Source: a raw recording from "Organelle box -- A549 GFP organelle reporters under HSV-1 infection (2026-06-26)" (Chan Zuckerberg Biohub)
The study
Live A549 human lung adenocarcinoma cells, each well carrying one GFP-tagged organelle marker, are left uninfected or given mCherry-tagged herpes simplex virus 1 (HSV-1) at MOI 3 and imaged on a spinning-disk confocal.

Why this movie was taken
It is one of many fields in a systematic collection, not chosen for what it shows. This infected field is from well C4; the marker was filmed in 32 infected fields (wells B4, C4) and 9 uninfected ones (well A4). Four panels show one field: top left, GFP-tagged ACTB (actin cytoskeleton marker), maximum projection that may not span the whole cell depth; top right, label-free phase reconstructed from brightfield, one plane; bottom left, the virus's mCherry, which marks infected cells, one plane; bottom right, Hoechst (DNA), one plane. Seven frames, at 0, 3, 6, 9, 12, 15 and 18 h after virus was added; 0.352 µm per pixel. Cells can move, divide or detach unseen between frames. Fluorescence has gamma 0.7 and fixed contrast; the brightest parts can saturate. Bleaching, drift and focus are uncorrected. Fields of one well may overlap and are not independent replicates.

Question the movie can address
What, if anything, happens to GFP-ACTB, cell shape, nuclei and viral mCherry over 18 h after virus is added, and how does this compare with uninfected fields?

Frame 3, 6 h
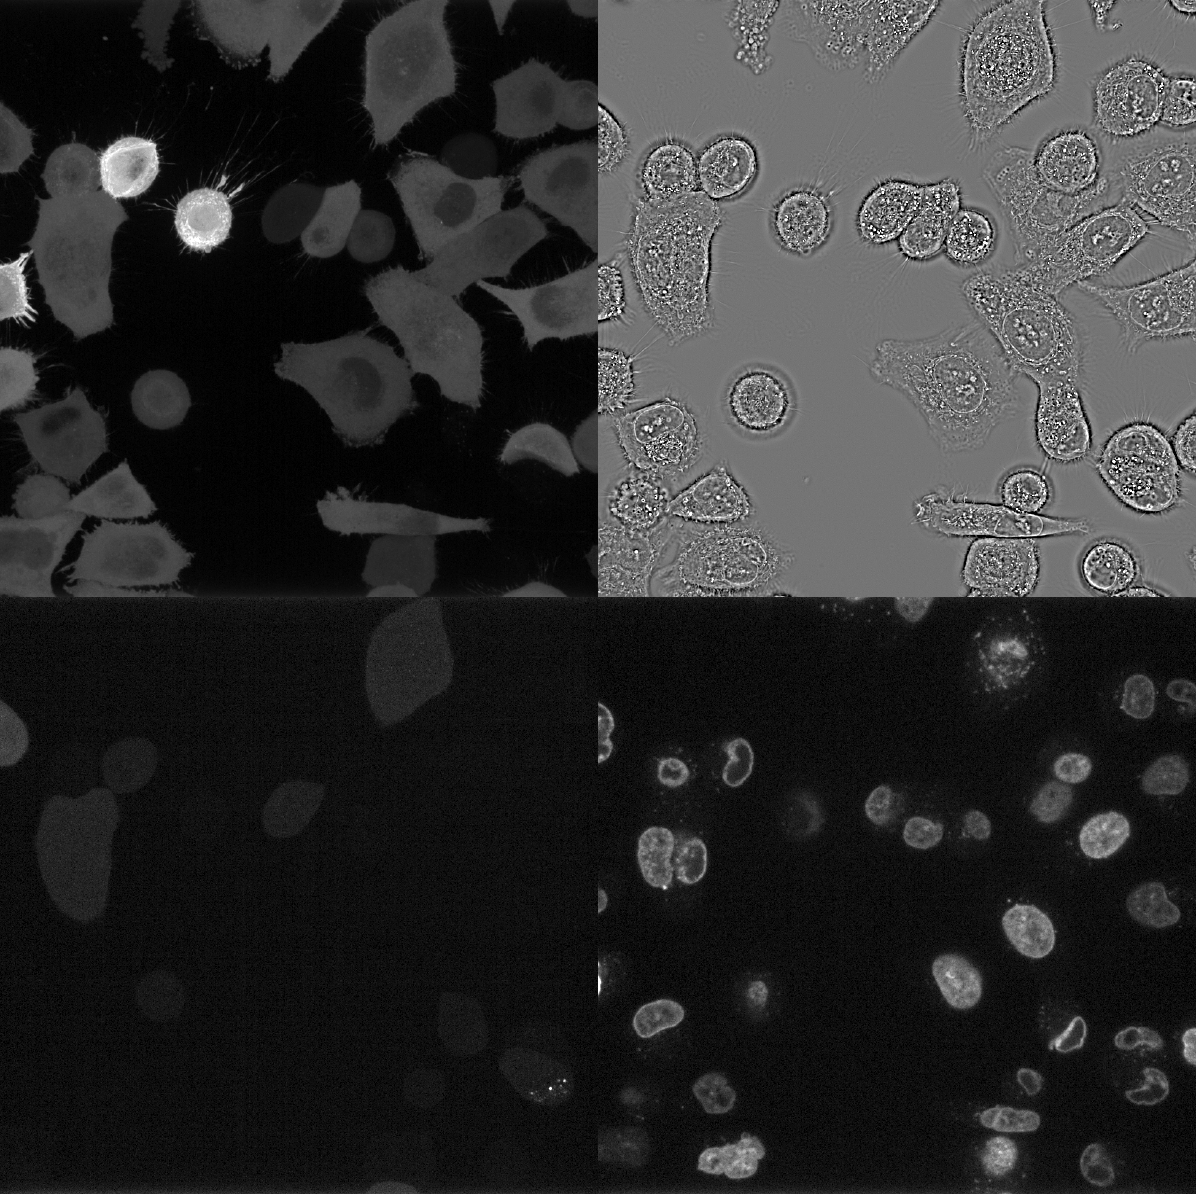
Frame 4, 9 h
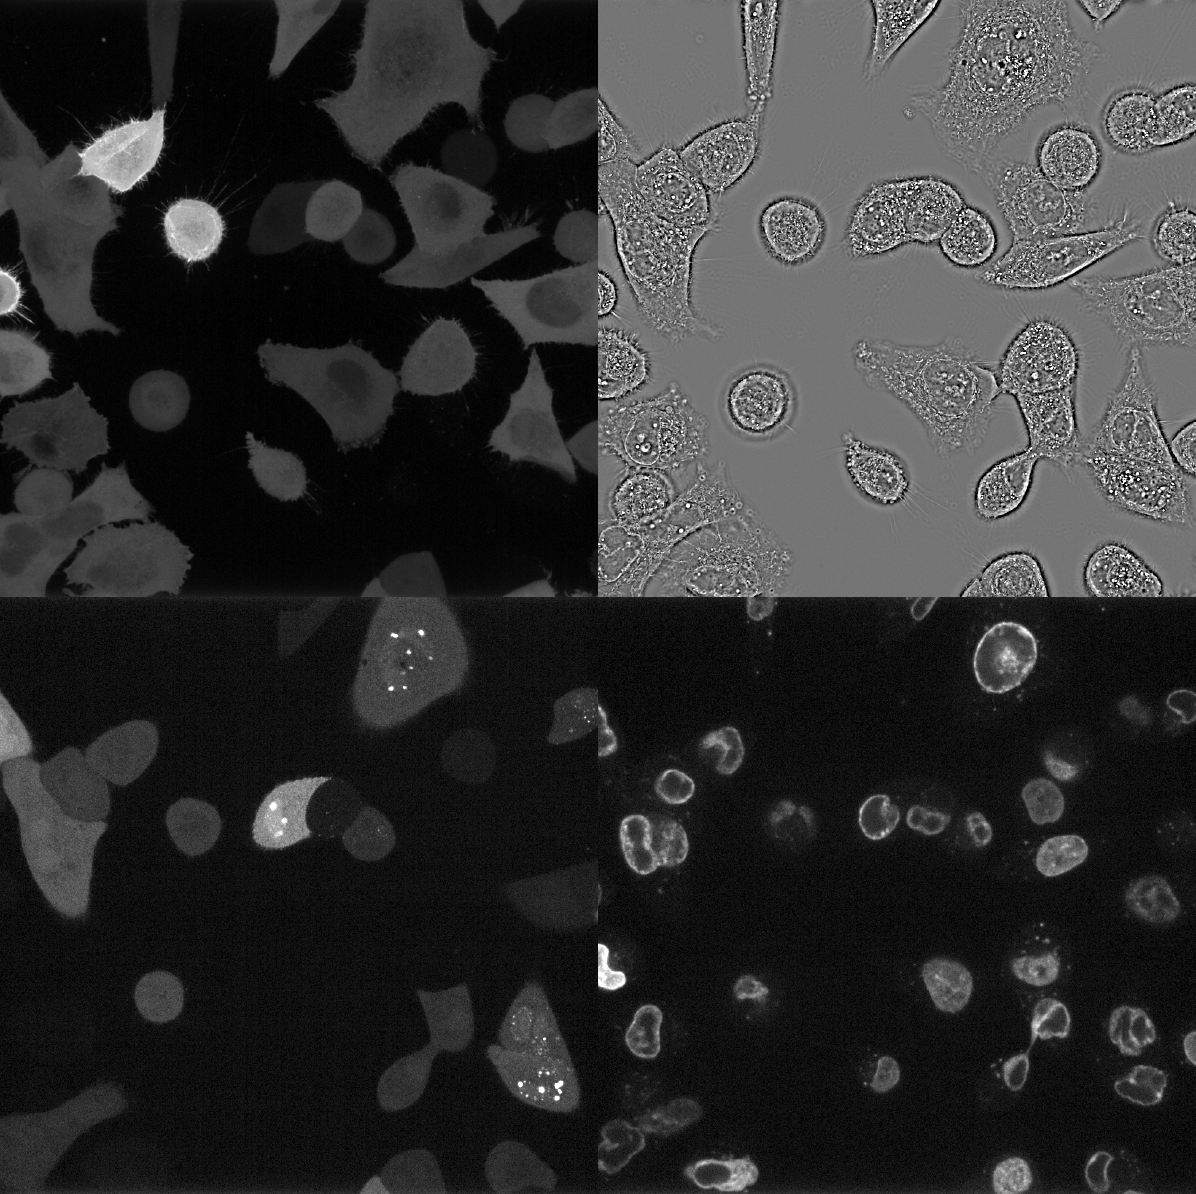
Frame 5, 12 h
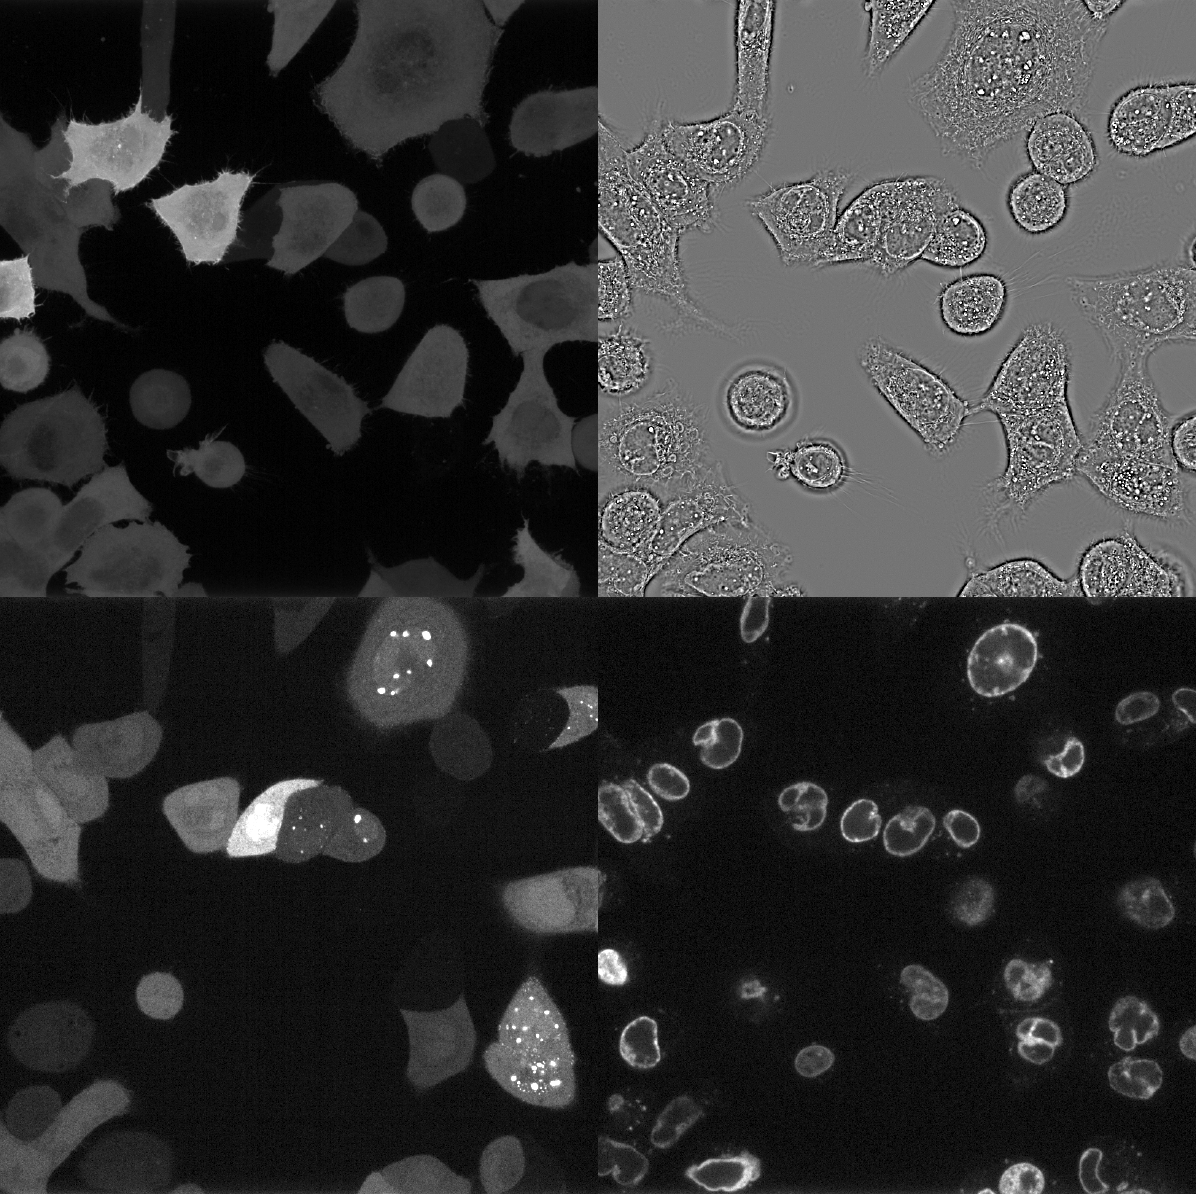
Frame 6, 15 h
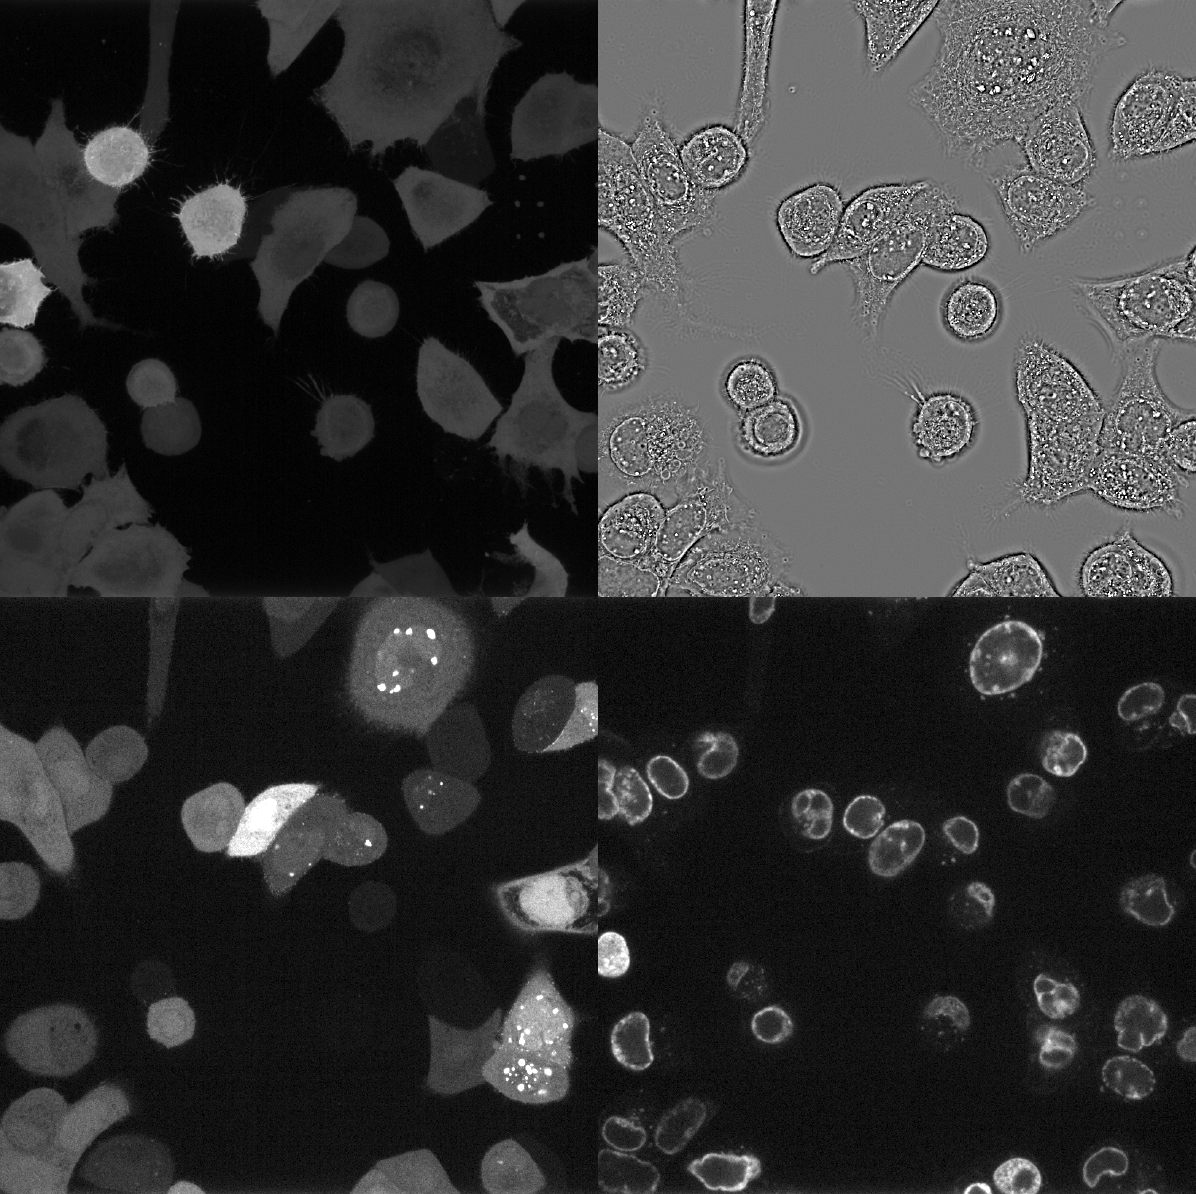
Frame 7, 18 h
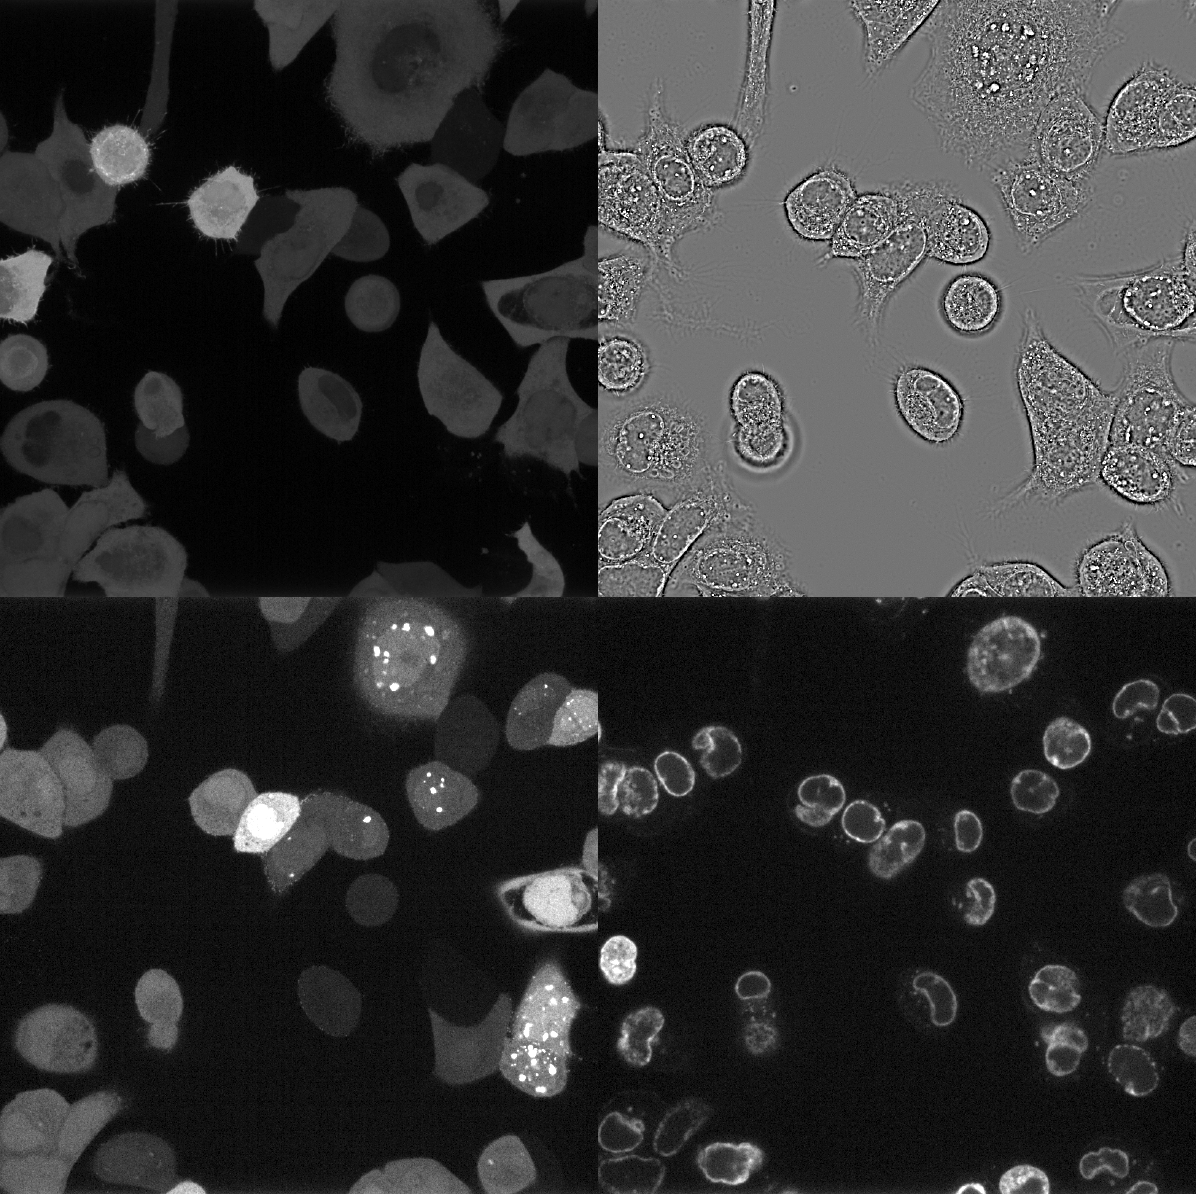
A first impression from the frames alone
A clear zone around an mCherry-bright nucleus excludes both viral product and GFP-ACTB. Seen: by 15 h a dark zone surrounds the bright nucleus, lacking mCherry and GFP-ACTB, with a thin positive outer rim; it persists at 18 h without collapse. The oval largely matches the Hoechst nucleus and the cell can be followed from 6 h, arguing against an internalised cell. Inference: a giant vacuole or swollen perinuclear/ER lumen would exclude cytosolic proteins this way. Most positive cells show no such zone, so it is not a general outcome at this stage.

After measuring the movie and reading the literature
One infected cell develops large clear spaces beside its nucleus
In 1 of about 113 virus-positive cells, large spaces poor in both the actin marker and the viral red protein opened beside the nucleus by 15-18 h, while the cell stayed attached and its red signal kept rising.

Not testable here: whether a membrane bounds the space, where it comes from, and whether the virus causes it. No membrane, lumen or fluid marker and no z-stack is available, and there is one cell.

That cell, 1 of about 113 mCherry-positive at 18 h in four infected fields, lies at the right edge of the field. Through 12 h, GFP-ACTB fills its cytoplasm up to the nucleus and mCherry has no trough on the left. At 15 h a mottled area beside the nucleus has lost much GFP, and mCherry is low in part of it. By 18 h the area is darker and smoother, with about 19% of cytoplasmic GFP left, and mCherry dips to 36-54 against a rim near 218. Phase shows a contour near it. No target pixel saturates. Nuclear and rim mCherry keep rising, so gross leakage is unlikely.

Several measurements cut against a simple clear ring. The spaces are two crescents at the poles, with no gap resolved along the top. GFP-dark and mCherry-dark areas coincide only partly: 22% of the left GFP-dark area at 15 h, 33% at 18 h, with an mCherry-positive rim inside it. A fixed mCherry disk did not fall at 15 h. A right-hand crescent outside the bright chromatin rim becomes nucleus-like, unexplained.

Could the imaging produce it? GFP is a maximum projection, which tends to hide voids, not make them, but it may not span the cell; mCherry is one plane. Different sampled depths could cause the mismatch, and they leave the true shape unknown. They do not readily explain change in three channels across two frames.

Large vacuolation is the best explanation (about 60%). Cell-in-cell or overlap is the main rival (about 15%): the partial mismatch favours it somewhat, but a single nucleus is tracked through all seven frames, it sits in continuous GFP cytoplasm at 12 h, and the left void meets its edge. A host nucleus beyond the field edge cannot be excluded.

No similar cell was found in three other infected movies or two uninfected ones. At 1 in 113, about 75 control nuclei at 18 h would be expected to show less than one, so the controls cannot establish virus dependence.

The record does not mention this. The nearest paper opened, PMC6080407, shows dilated ER/perinuclear space and vacuoles in HSV-1 by electron microscopy at smaller scale; soft X-ray tomography reports narrower juxtanuclear vesicles. What remains new is the size and live timing in one cell: a prompt to inspect the z-stack and other fields, not a viral phenotype.

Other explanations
1) Cell-in-cell or two overlapping cells, about 15%. For: at 18 h a sharply bordered oval with clear space and an outer shell; an mCherry-positive, GFP-poor rim inside the GFP-dark area; field edge could hide a host nucleus. Against: one nucleus of steady shape is tracked in the cell at 0-18 h, with no second nucleus in view; continuous GFP cytoplasm around it at 12 h; the left void meets the nuclear edge without an intervening cytoplasm; no cell seen entering. 2) Organelle-dense cytoplasm excluding soluble protein, or endoplasm retraction, about 15%. For: granular phase at 15 h. Against: optically clearer and GFP lower at 18 h. 3) Gap, focus or depth-sampling artefact, about 5%: GFP projection may not span the cell and mCherry is one plane. Against: present in GFP, mCherry and phase in two frames. 4) Necrotic swelling/leakage, about 5%: mCherry keeps rising. Swelling of the nuclear-envelope lumen is a sub-form of the best explanation, not supported over others: no gap along the top.

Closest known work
NEAREST OPENED: PMC6080407 (passages): EM of HSV-1/BoHV-1, dilated ER/perinuclear space with virions, notably after brefeldin A, and vacuoles that may enlarge to engulf multiple virions. Same: enlarged lumens in HSV-1 infection. Differs: fixed EM, small scale, no ~10 um void or time course in passages read. What is left as new: only the size and live timing in one cell. Also opened in passages: PMC4306828, Golgi stacks surrounded by vacuoles or dilated cisternae late in wild-type HSV-1; PMC6681629, US3-null nuclear and Golgi membrane proliferation; PMC9262197, juxtanuclear vesicles increase but become narrower, opposite direction; PMC6249643, live label-free HSV cytopathic effect, no vacuole mention returned; PMC10264389, outer-nuclear-membrane swelling under ER stress without virus. Search text only, not opened: PMC4329815 (methuosis), PMC11546839 (paraptosis), PMC10907354 (entosis).

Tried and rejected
Closing-based GFP detector finds the target but mostly flags gaps and nuclei; infected 15-18 h hits inspected. mCherry-hole detector at 9-18 h in four infected movies finds the target at 15 and 18 h, plus four C_4_13 hits and one 12 h main-field hit; tiles of three hits (C_4_13 18 h; C_4_13 15 h and main 12 h with shifted centres) show intercellular gaps or ordinary cells, and the other two match a gap between cells. Enclosed-GFP-hole detector: 15-18 h control hits look like gaps, margins or nuclei; earlier control hits were not viewed. The detectors can miss small vacuoles, which were not counted. Overlap of C_4_13 with this field: no consistent offset; a positive control gave 0.998. The mCherry outline being smaller than GFP is common in spread cells, so not evidence for two cells; the mCherry rim inside the GFP-dark area remains unexplained. Nuclear shrinkage: thresholded area does not fall.

